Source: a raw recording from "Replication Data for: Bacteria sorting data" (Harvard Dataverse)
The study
Group A Streptococcus is carried by flow through a deterministic lateral displacement (DLD) device, a microfluidic pillar array that sorts particles by effective size (device 1 of the paper). The species is non-motile, so movement is passive. Strain, flow rate and whether the bacteria were alive are not recorded.

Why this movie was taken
The deposit holds all videos and images of bacteria in the device and in batch; this is one of several short clips of passages along pillar rows. The authors cropped it to about two rows, apparently in the section with the first critical diameter (inferred). Flow runs left to right. Large fixed circles are pillars; small moving objects are inferred to be bacteria or clusters. Top: transmitted light (probably brightfield), grey, no fluorescent marker. Bottom: the same frames, lightly smoothed, with static background and pillar vibration subtracted; mid-grey is no change, dark and bright are optical contrast, and faint pillar outlines are artefacts. All 63 frames of the clip are kept, from a JPEG-compressed source, enlarged 2x. The file name says 40X; frame interval, duration and pixel size are unknown. No stimulus is recorded.

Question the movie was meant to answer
What path does an object carried by the flow take relative to the pillar rows?

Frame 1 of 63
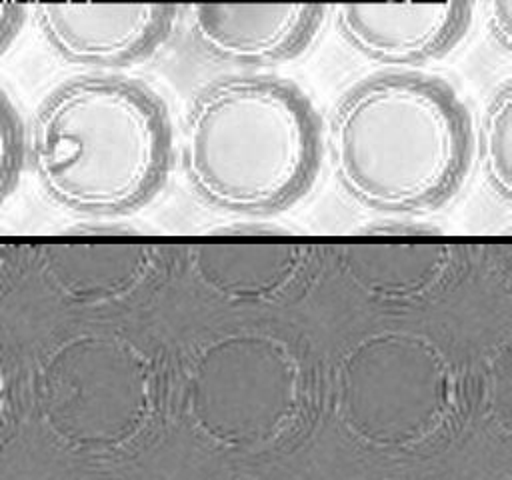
The system is Group A Streptococcus carried through a pillar array, where the size and shape of each cell or chain should decide its route. These round bacteria, typically just under a micrometre across, divide along one axis, and daughters often stay joined by their walls, so a culture usually holds single cocci, pairs, chains and clumps. They have no flagella, so flow, Brownian motion and contact with pillars set their path.

In DLD devices generally, flow is laminar and each pillar row is slightly offset from the next. An object below the critical diameter follows its streamline and zigzags through the gaps. A larger one is pushed out of the stream beside each pillar and is displaced along the array's tilt. A chain complicates this, because its effective size depends on its orientation as it passes a pillar. The clip asks which path a carried object takes here.

At the start, no bacterium or cluster can be made out in the lanes: the background-subtracted view is almost flat between pillars, leaving only residual pillar outlines. The bright, dark-edged feature at the upstream side of one pillar nearly cancels out, so it is static, probably a pillar defect or lodged material rather than a passing chain.

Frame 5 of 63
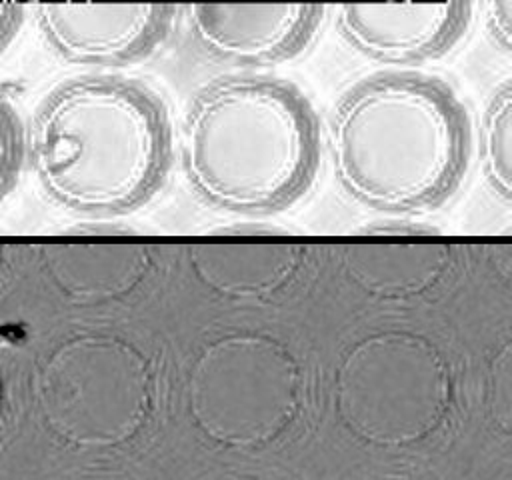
A streptococcal body, probably a short chain or small clump, is now being carried into view along the lane between two pillar rows. It enters just after the start and its leading end moves downstream by a similar step each frame, as expected of a passive object in steady laminar flow.

The body is already about a fifth of a pillar's width long by the current frame, and it looks elongated and uneven, with a paler centre between dark parts. That fits several joined cocci better than one, though defocus can also produce a pale centre, so the cells cannot be counted.

The body emerges past the downstream shoulder of the first pillar, close to the level of the pillar tops and nearer this row than the one above. It sinks only slightly toward the gap behind that pillar. The next pillar will test its route: zigzagging would take it down through the gap, whereas displacement would carry it over the top.

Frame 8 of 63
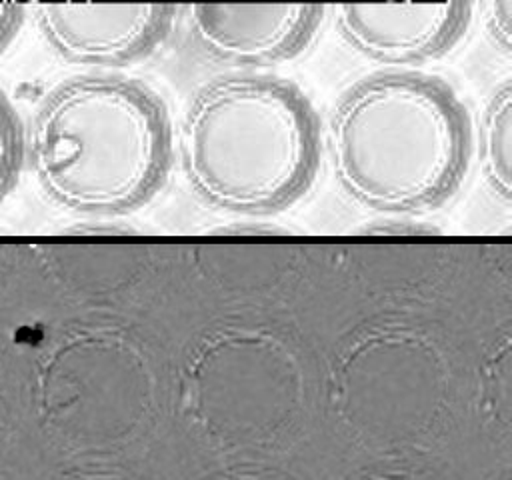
The streptococcal body is now passing over the gap between the first pillar and the next without being drawn into it. Its slight sinking levels off while its downstream steps stay nearly equal, so flow is still carrying it along the lane and it has not stuck to a wall. This leans toward displacement, but the body still sits low enough to meet the next pillar's upstream shoulder, so the route is not yet settled.

Now fully in view, the body shows two joined lobes, the trailing one larger, with a small projection on the leading one. It is probably a few cocci held together after division, or a small clump. The lobes keep their order and spacing and their long axis stays roughly along the flow, so it moves as one unit with little rotation. The pale centre noted earlier has largely gone, so it was probably an optical effect and not a gap between cells.

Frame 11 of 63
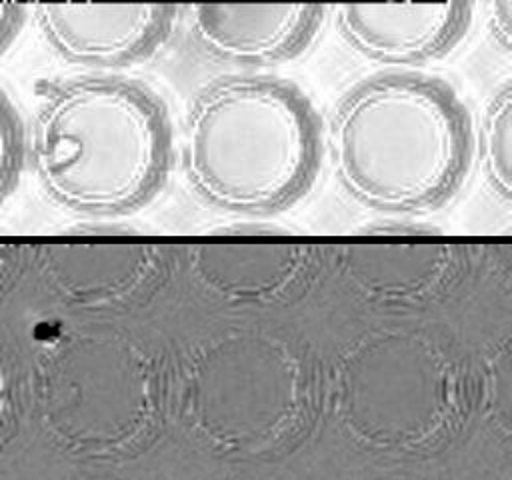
The streptococcal body has reached the upstream shoulder of the next pillar and is being steered over it, not down into the gap. Its sinking has reversed into a slight rise that steepens from frame to frame, while its downstream steps stay nearly equal, so there is no sign of capture at the wall. Laminar flow splits around a pillar, and the body is evidently in the upper branch. Its side may also be pressed outward by the pillar, but the bright fringe between them is probably optical and does not prove contact.

The body still travels as one unit, lengthwise to the flow with its small projection leading. Its lobes look more merged, which could reflect slight rolling or overlap with the pillar's optical edge.

My earlier test was too simple: zigzagging objects also pass over most pillars before crossing a gap, so this pass favours displacement only if it repeats downstream.

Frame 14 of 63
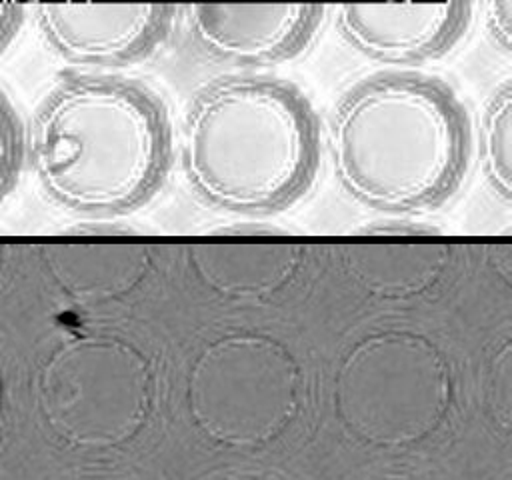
The streptococcal body is climbing the pillar's upstream shoulder into the narrowing space below the row above, still on the upper branch of the flow. It keeps rising, and its downstream steps lengthen by about a third, as expected when the same flow squeezes through a narrower passage. It neither slows nor lingers, so there is no sign of adhesion. Just short of the pillar's top it already lies near mid-lane, so carriage by the diverging stream could explain much of the climb. A push from the wall is possible but not demonstrated.

The leading end seems to dip toward the pillar as the body becomes more compact and its upper projection fades. Flow is slower near the wall, and that shear would turn a rigid group of joined cocci in this sense, so it is probably rotating. A thin dark strand now shows between body and pillar; it could be another part of the cluster or interference with the pillar's optical edge.

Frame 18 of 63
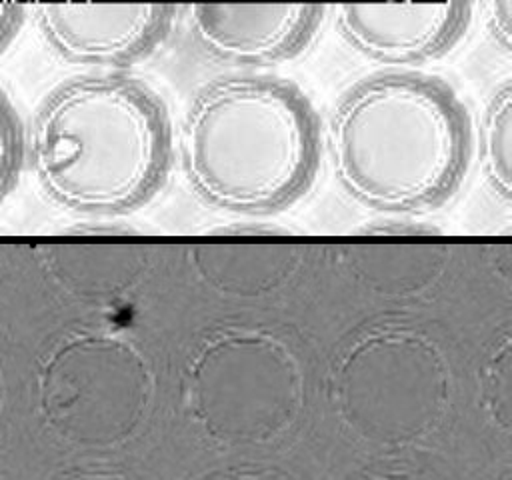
The streptococcal body has cleared the pillar's crest through the narrowest part of the lane, without being caught. It speeds up sharply there: its downstream steps grow from frame to frame and are nearly twice as long just past the crest as on the upstream shoulder, as expected when the same flow is squeezed between two pillars. Its climb ends as the flow stops diverging around the pillar, and it travels almost level near mid-lane over the crest. Any contact with the wall was too brief or weak to hold it.

Its outline changes in the constriction: the lengthwise form becomes compact, then briefly upright with a smaller lobe toward the row above, then compact again. A small group of joined cocci turning or rolling would do this, but the lobes cannot be followed well enough to confirm the rotation sense I proposed. Turning could alter its effective width mid-passage. The strand beside the pillar has disappeared, either tucked in by rotation or lost as an optical fringe.

The flow now widens toward the next gap, where the route will be tested again.

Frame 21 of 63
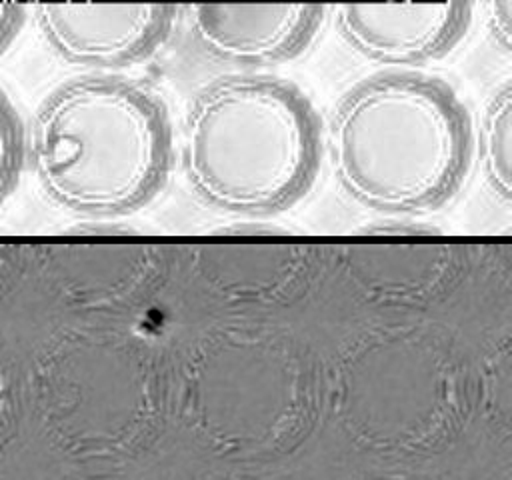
The streptococcal body is leaving the constriction and slowing as the lane opens toward the next gap. Its downstream steps shorten by more than a third, as expected when the same flow spreads through a wider passage. Adhesion is unlikely because the body is clear of both pillars.

It has barely begun to sink, and its passage of this pillar is not symmetrical. At the pillar's downstream shoulder it rides higher than it did the same distance before the crest, by more than half its own thickness. Slow flow that merely parts around a pillar and closes again should return a small passive body to about its earlier level. In other pillar arrays such a loss of symmetry marks a collision that leaves a net sideways shift (PMC4985627). The pillar therefore probably pushed this body out of its stream, although contact itself was not seen and the static feature on the pillar's upstream side could also have disturbed the local flow. The gap itself is still ahead.

The compact form now resolves into two touching lobes, the larger one leading and nearer the row above, the smaller trailing. They move together, so the pale line between them may be a junction between cocci or groups of cocci, though defocus could also produce it. The upper end moves ahead as the body tilts, fitting the shear-driven rotation proposed earlier.

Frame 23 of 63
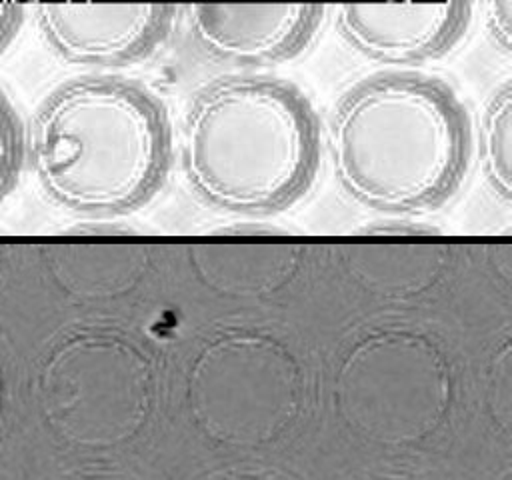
The streptococcal body is drifting over the mouth of the next gap and sinking gently, by about a third of its forward travel. Some of the flow here should turn into the gap, so this small descent suggests that the body lies mostly in the stream continuing along the lane. It stays above the level of the pillar tops, not far below mid-lane, and its downstream steps stay short, as expected where the passage is wide. It has not yet crossed the gap, so a second crossing on this side of the row is not established.

The body is also turning. Its upper end keeps moving ahead while the trailing end lags on the side of the pillar just passed, which supports shear-driven rotation. The pale line between the lobes is now bridged on the downstream side, giving a bent, zigzag outline. My two-lobe description was probably too simple: a short kinked chain or clump, seen from a changing angle, fits better, though changing focus could also alter the apparent joins. The parts still travel together.

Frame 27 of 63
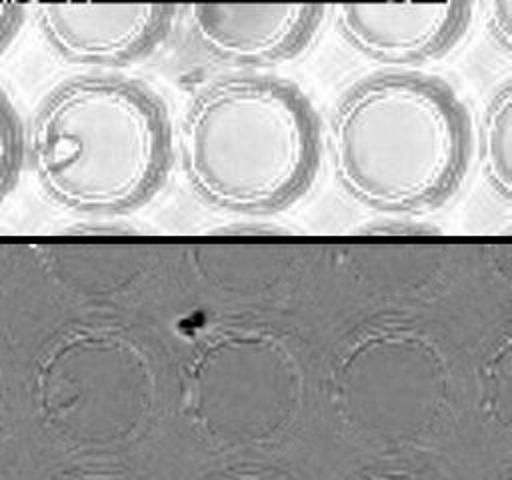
The streptococcal cluster has crossed the second gap without being drawn into it, so it has stayed on the same side of the pillar row twice. Its slight sinking stops partway across, and it runs almost level to the next pillar's upstream shoulder, in the stream that continues along the lane. Its downstream steps lengthen slightly as the lane begins to narrow again, with no sign of sticking.

In mid-gap it rode higher than in the previous gap by about half its own thickness, so the rise over the last pillar was not undone behind it. That net shift away from the row supports displacement more strongly than the crossing does: in a DLD array with a small row offset, a zigzagging object can also pass many pillars before it crosses a gap. The cluster should need less deflection to clear the pillar ahead.

The cluster keeps tilting, its leading upper lobe moving ahead and its outline becoming lower and more lengthwise. The kinked form closes into a compact wedge with a small projection beneath. This fits continued rolling of joined cocci, although bending at the joins or defocus could contribute.

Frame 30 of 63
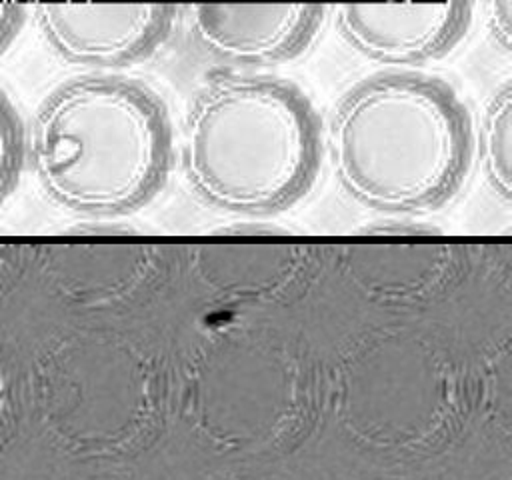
The streptococcal cluster is being lifted over the third pillar it meets, again on the upper branch of the flow and with only a shallow climb. It rises by about a fifth of its forward travel, so the prediction that it would need little deflection holds so far. Its downstream steps lengthen as the lane narrows, so it is speeding up with the squeezed flow and shows no sign of sticking. Because it stays near mid-lane, the diverging stream alone could explain this gentle rise, with no need for a push from the wall.

The cluster also turns more lengthwise to the flow: its lower projection shrinks away and the wedge flattens into a short bar, its leading end still slightly raised. Elongated bodies in shear typically turn slowly while near this alignment, and the accelerating flow also favours it. Alignment would reduce its effective width at the constriction, although rolling or defocus could hide the projection. The crest is still ahead.

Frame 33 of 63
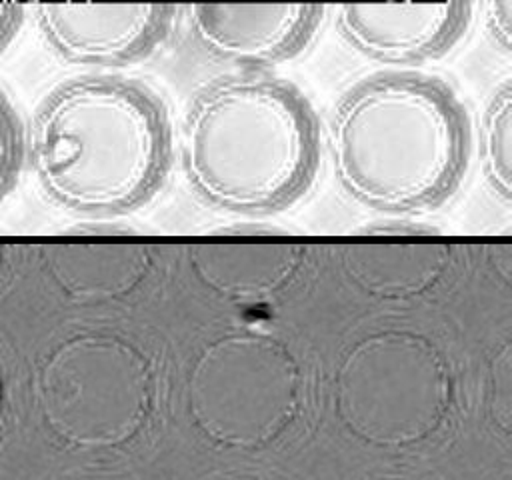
The streptococcal cluster is now passing the crest of the third pillar through the narrowest part of the lane, again without being caught. Its gentle climb flattens to level travel near mid-lane as the flow stops diverging, and its downstream steps lengthen by about a third or more, as expected of a passive body in squeezed flow. It needed only a slight lift, and visible space remains between it and the pillar below, so the stream alone could have carried it over. The next gap remains the better test of displacement.

The raised leading end comes level and then dips slightly, continuing the shear-driven turn. The lengthwise alignment does not last through the constriction: the body shortens, with a second dark part on the side of the row above. A similar upper lobe appeared at the previous crest, so my earlier reading of it as rolling cocci is less secure; interference with the nearby pillar's optical edge could produce it both times.

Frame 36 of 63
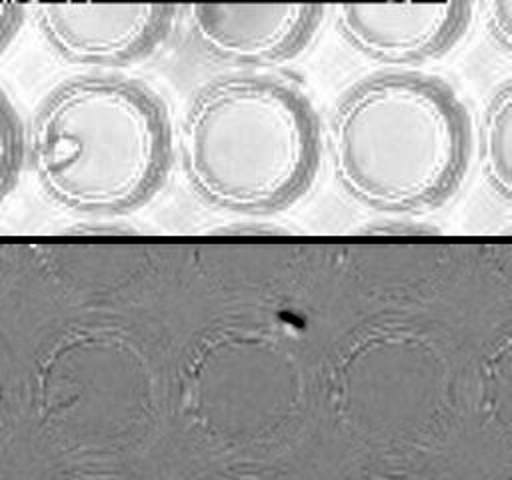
The streptococcal cluster has cleared the third pillar's crest and is being carried past its downstream shoulder, slowing as the flow spreads toward the next gap. Its downstream steps shorten progressively, as they did after the previous pillar, and it sinks by about a fifth of its forward travel. It stays clear of the wall and only slightly below mid-lane. That modest descent is expected as streamlines close behind a pillar, so it does not yet signal a crossing.

The body now looks like a single short rod, fitting a short chain of joined cocci seen side-on. Its leading end dips steadily, ending about twice as steep as its path; the body is therefore turning, not simply following the stream, and shear remains the likely cause.

The second dark part lags toward the row above, thins to a faint strand and disappears. That strengthens the optical-edge explanation and further weakens my rolling interpretation at the crests, though a part leaving focus remains possible.

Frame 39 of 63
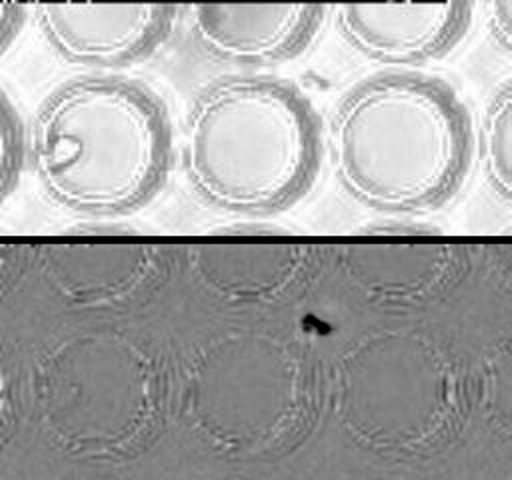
The streptococcal cluster has been carried about halfway across the mouth of the third gap without being drawn in. Its downstream steps keep shortening as the flow spreads between pillars. It still sinks, by about a quarter of its forward travel but now easing, so the body remains mainly in the stream continuing along the lane. It has come down to almost the same depth as in the second gap and almost mirrors its approach to the pillar just passed. Unlike the earlier passage with its net rise, this one looks nearly reversible, as expected if the flow carried the cluster over the third pillar without pushing it further aside. A third crossing is not yet established.

The dipping of its leading end largely stops, with the long axis staying tilted, so shear-driven turning is weak or not resolved here. Its outline opens from a rod into two lobes joined by a waist, with a smaller knob beneath the trailing lobe. My simple-rod description was too narrow: several joined cocci in a kinked chain or clump fit better. Rolling about the long axis could expose the knob away from the pillar's optical edge, though refocusing could too.

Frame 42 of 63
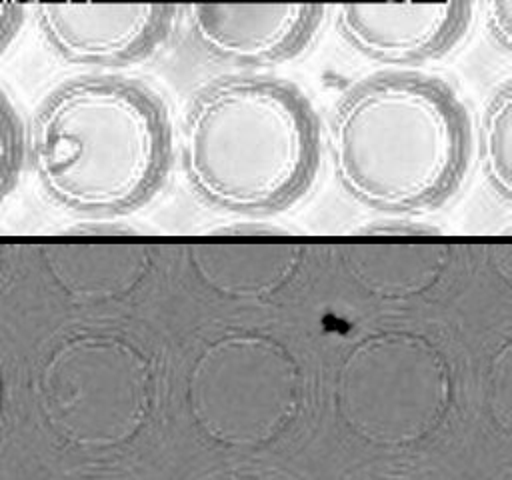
The streptococcal cluster has been carried across the third gap without entering it, and most of the body now lies over the fourth pillar's upstream shoulder. Its sinking stops and its path becomes level, with the first hint of a rise as the stream begins to divide around the pillar. Its downstream steps no longer shorten but stay short and nearly equal, fitting the slow, wide part of the lane without adhesion.

This third crossing on the same side adds support for displacement. The cluster meets this pillar only marginally lower than the last, too small a change to establish a drift. It therefore keeps most of the height gained at the second pillar, although a very slow return toward the row cannot be excluded.

The body still travels with its leading lobe dipped toward the pillar, and its tilt only fluctuates, so continued turning is not resolved. The knob beneath the trailing lobe narrows, merges, then broadens again. Its recurrence favours a real part of a kinked cluster, with slight rolling or defocus altering its outline.

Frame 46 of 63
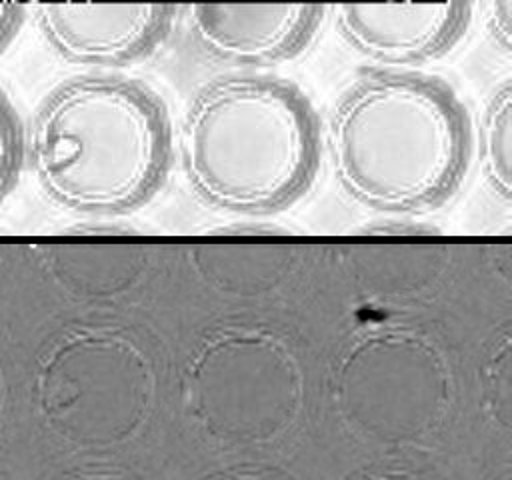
The streptococcal cluster is being lifted over the fourth pillar's upstream shoulder and back to about mid-lane, still on the upper branch of the flow. It rises by nearly a third of its forward travel, somewhat more steeply than over the corresponding part of the third pillar, but from nearly the same starting level. Its downstream steps almost double, so it speeds up with the squeezed flow and shows no sign of sticking. The lift is smooth and the body stays clear of the wall, so diverging flow could account for it without a push from the pillar. Regaining mid-lane weakens the suggestion of drift toward a zigzag crossing, but the crest and next gap are still ahead.

The dipped leading end swings up until the body lies nearly lengthwise. That is opposite to the shear-driven turn I proposed earlier; alignment with the accelerating, converging stream fits better. The lobes merge and the lower knob fades, through slight rolling or the pillar's optical edge.

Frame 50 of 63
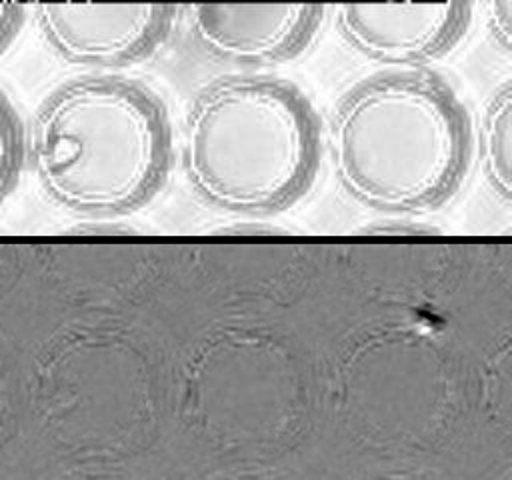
The streptococcal cluster has been carried over the fourth pillar's crest and onto its downstream shoulder, still on the same side of the row. Its climb levels off before the crest and turns into slight sinking beyond it, as expected when the stream stops diverging and begins to close behind the pillar. Its downstream steps stay long and nearly equal throughout the constriction, so nothing holds it at the wall, although brief contact cannot be excluded beside the pillar's blurred optical rim.

The cluster lies lengthwise up to the crest, then its leading end dips sharply, more steeply than its path, much as it did after the third pillar. Shear could start this tilt and the widening, slowing flow could amplify it, whereas converging flow before each crest tends to restore alignment. The body may therefore wobble with each pillar instead of tumbling steadily.

The upper dark band returns at the crest and then shrinks, further supporting an optical-edge origin. The next gap is still to be crossed.

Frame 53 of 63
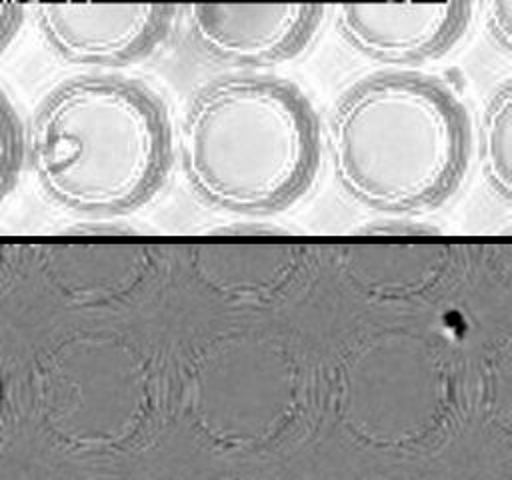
The streptococcal cluster is being carried off the fourth pillar's downstream shoulder toward the next gap, slowing as the flow spreads. Its downstream steps shorten by nearly half, and it sinks by about a quarter of its forward travel, as expected where streamlines close behind a pillar. Open fluid now separates it from the wall, so adhesion is unlikely. It lies near the level of the pillar tops but has not reached mid-gap, so a fourth crossing is not established.

The body keeps turning: its leading end swings down until the long axis lies more across the flow than along it. Slower flow near the pillar would turn it this way, and decelerating flow, which stretches objects crosswise, would help. This goes further than the dip after the third pillar, so my proposed wobble may be incomplete; it could be tumbling.

The body also shortens into a larger upper lobe and a smaller lower one, fitting a kinked group of cocci seen from a new angle, though refocusing could contribute.

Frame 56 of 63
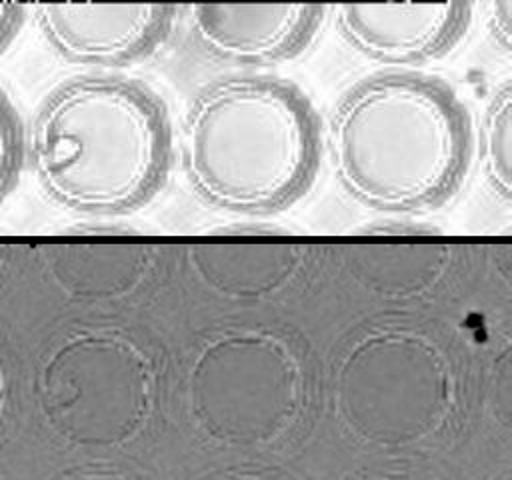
The streptococcal cluster has been carried to about the middle of the fourth gap without being drawn in. Its downstream steps stay short, as expected in the wide, slow part of the lane. Its upper lobe hardly sinks, so most of the body still follows the stream along the row. Its lower lobe hangs closer to the gap and the next pillar's upstream shoulder, and a fourth crossing is not yet established.

The cluster stays steeply crosswise and keeps turning in the same sense, a little more slowly than behind the pillar. This is more rotation than after the third pillar, where the dip stopped, so tumbling is becoming more likely than wobble. The crosswise posture gives it a larger width across the lane, which could make the next pillar deflect it more strongly.

The lower lobe briefly pales, then darkens into a distinct body joined to the larger one by a narrow waist. Both move together, which fits linked cocci or groups of cocci; rolling or refocusing, not separation, probably exposed the join. A two-lobed form also appeared in the third gap.

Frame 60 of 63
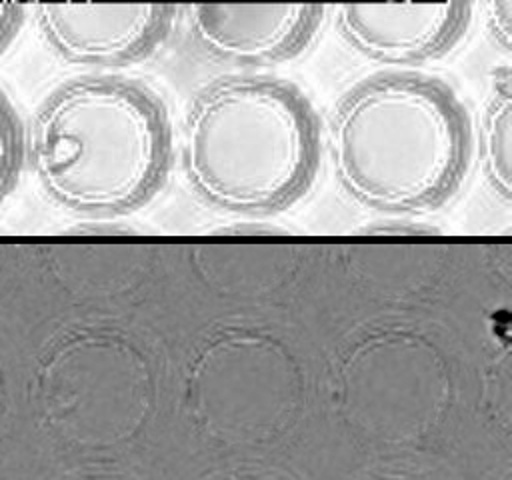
The streptococcal cluster has now been carried across the fourth gap without entering it and lies over the next pillar's upstream shoulder, again on the same side of the row. Its upper lobe's path turns into a slight rise as the stream begins to divide. This fourth crossing adds support for displacement, though a zigzag path with a long period would still fit.

The turn continues. The lower lobe, nearest the pillar, takes shorter steps while the upper lobe keeps pace, so the long axis goes from leading-end-down to about crosswise. Slower fluid near the pillar would cause this, and it continues the earlier sense of rotation, favouring tumbling over wobble, although no full turn has been seen.

The lobes stay together. A pale patch and a strand beside the lower lobe appear only at the pillar's rim, so they are probably optical, and contact is not proven. The leading side is now at the edge of view.

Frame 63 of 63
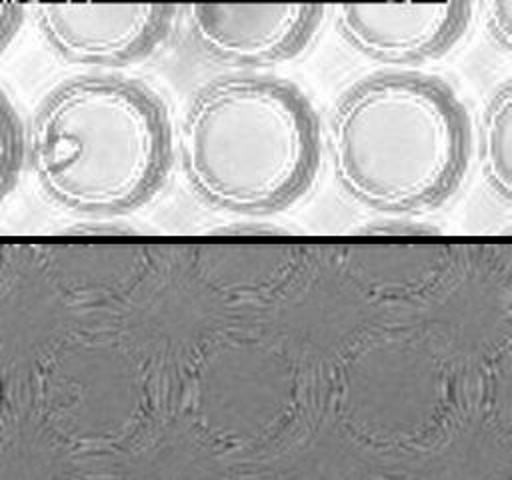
The flow carries the streptococcal cluster out of view over the upstream shoulder of the fifth pillar, leaving the lane empty. The upper lobe leaves first. The lower, pillar-side part, still rising slightly, is the last visible and is gone one frame later. That order fits the continuing turn, with the pillar-side lobe lagging in slower fluid, but the view ends before a full tumble can be confirmed. Nothing detectable stays behind on the visible pillars; the stronger pillar outlines come from imperfect background subtraction.

Over the whole passage, the cluster crossed four gaps on the same side of the row. At the second pillar it came out higher than it went in, by about half its own thickness; its passages of the third and fourth pillars were nearly symmetrical, and it kept most of that gain up to the fifth. Flow parting and closing around a pillar should not by itself leave such a shift, so a push at the second pillar is likely. This favours displacement, as expected for an effective size above the local critical diameter. Contact was not resolved, the row offset is unknown and the fifth passage is incomplete, so a long-period zigzag cannot be ruled out. One cluster cannot establish how the strain sorts.

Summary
Group A Streptococcus cannot swim, so flow, shear and contact with pillars set its route. Its cocci often stay joined after division, so size, shape and orientation can all affect sorting. The frame interval is unknown, so times are frame numbers.

The lane starts empty (1). One body, probably a short kinked chain or clump, begins to enter at frame 2, is fully in view by about 6–7 and crosses the first gap by about 11. It is lifted over the next pillar, reaching its crest at 16–17, and comes down less than it rose. It then crosses the second gap (21–27), the next crest (32–33), the third gap (36–42), another crest (about 48) and the fourth gap (53–60). It leaves over the fifth pillar's upstream shoulder by 63.

The body speeds up in constrictions, to more than twice its pace over the gaps, as a passive object in laminar flow should. It is compact or upright at frames 17–18, lengthwise at 46–47 and turns crosswise over 53–60, and it stays together throughout. No lasting adhesion is seen.

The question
The movie answers this largely for one object. It follows a single lane, rising over pillars and sinking modestly behind them, and crosses four gaps without entering any (about 5–11, 21–27, 36–42 and 53–60).

The most telling passage is the second pillar. The body leaves it higher than it approached, by about half its own thickness. The third and fourth passages are nearly symmetrical, and the body crosses all three visible crests at almost the same level near mid-lane. Flow that parts and closes around a pillar should return a small tracer to about its earlier level; in other pillar arrays a net sideways shift marks an irreversible collision (PMC4985627). A push at the second pillar is therefore likely, although contact was not resolved and static material on that pillar could have disturbed the flow.

This favours displacement, with an effective size above the local critical diameter, and agrees with the depositors' label for the clip, "displaced". A zigzag with a long period is not excluded, because the row offset is unknown. One body cannot describe the population.

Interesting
1. The one clear sideways shift comes at the second pillar, which the body approached lowest and while it was turning; it shifts little at the third and fourth, approached higher. A pillar may act only on bodies that come close enough, and posture could set that distance: effective size of non-spherical particles in DLD depends on orientation (PMC7770818). The shift is fairly certain; the role of posture, and full tumbling, are not. Faster, higher-magnification tracking of many chains of known length entering at different heights, compared with single cocci and simulations, would test this.

2. The lobes stay joined through four gaps and three complete constrictions. Uncleaved septal wall or surface adhesion could hold them; in a related streptococcus, loss of a wall hydrolase leaves cells in long chains that the purified enzyme disperses (PMC5393624). Cohesion is fairly certain; rigidity and cause are not. Wall and membrane stains, higher flow rates, and enzymatic or sonic chain dispersal could separate these explanations.

3. The cluster leaves nothing detectable on the visible pillars, although this species carries surface adhesins in general. Brief contact, surface coating or the capsule could prevent attachment, or it may never have touched. Confidence in a biological cause is low. Near-wall imaging with capsule or adhesin mutants, on coated and uncoated pillars, would help.

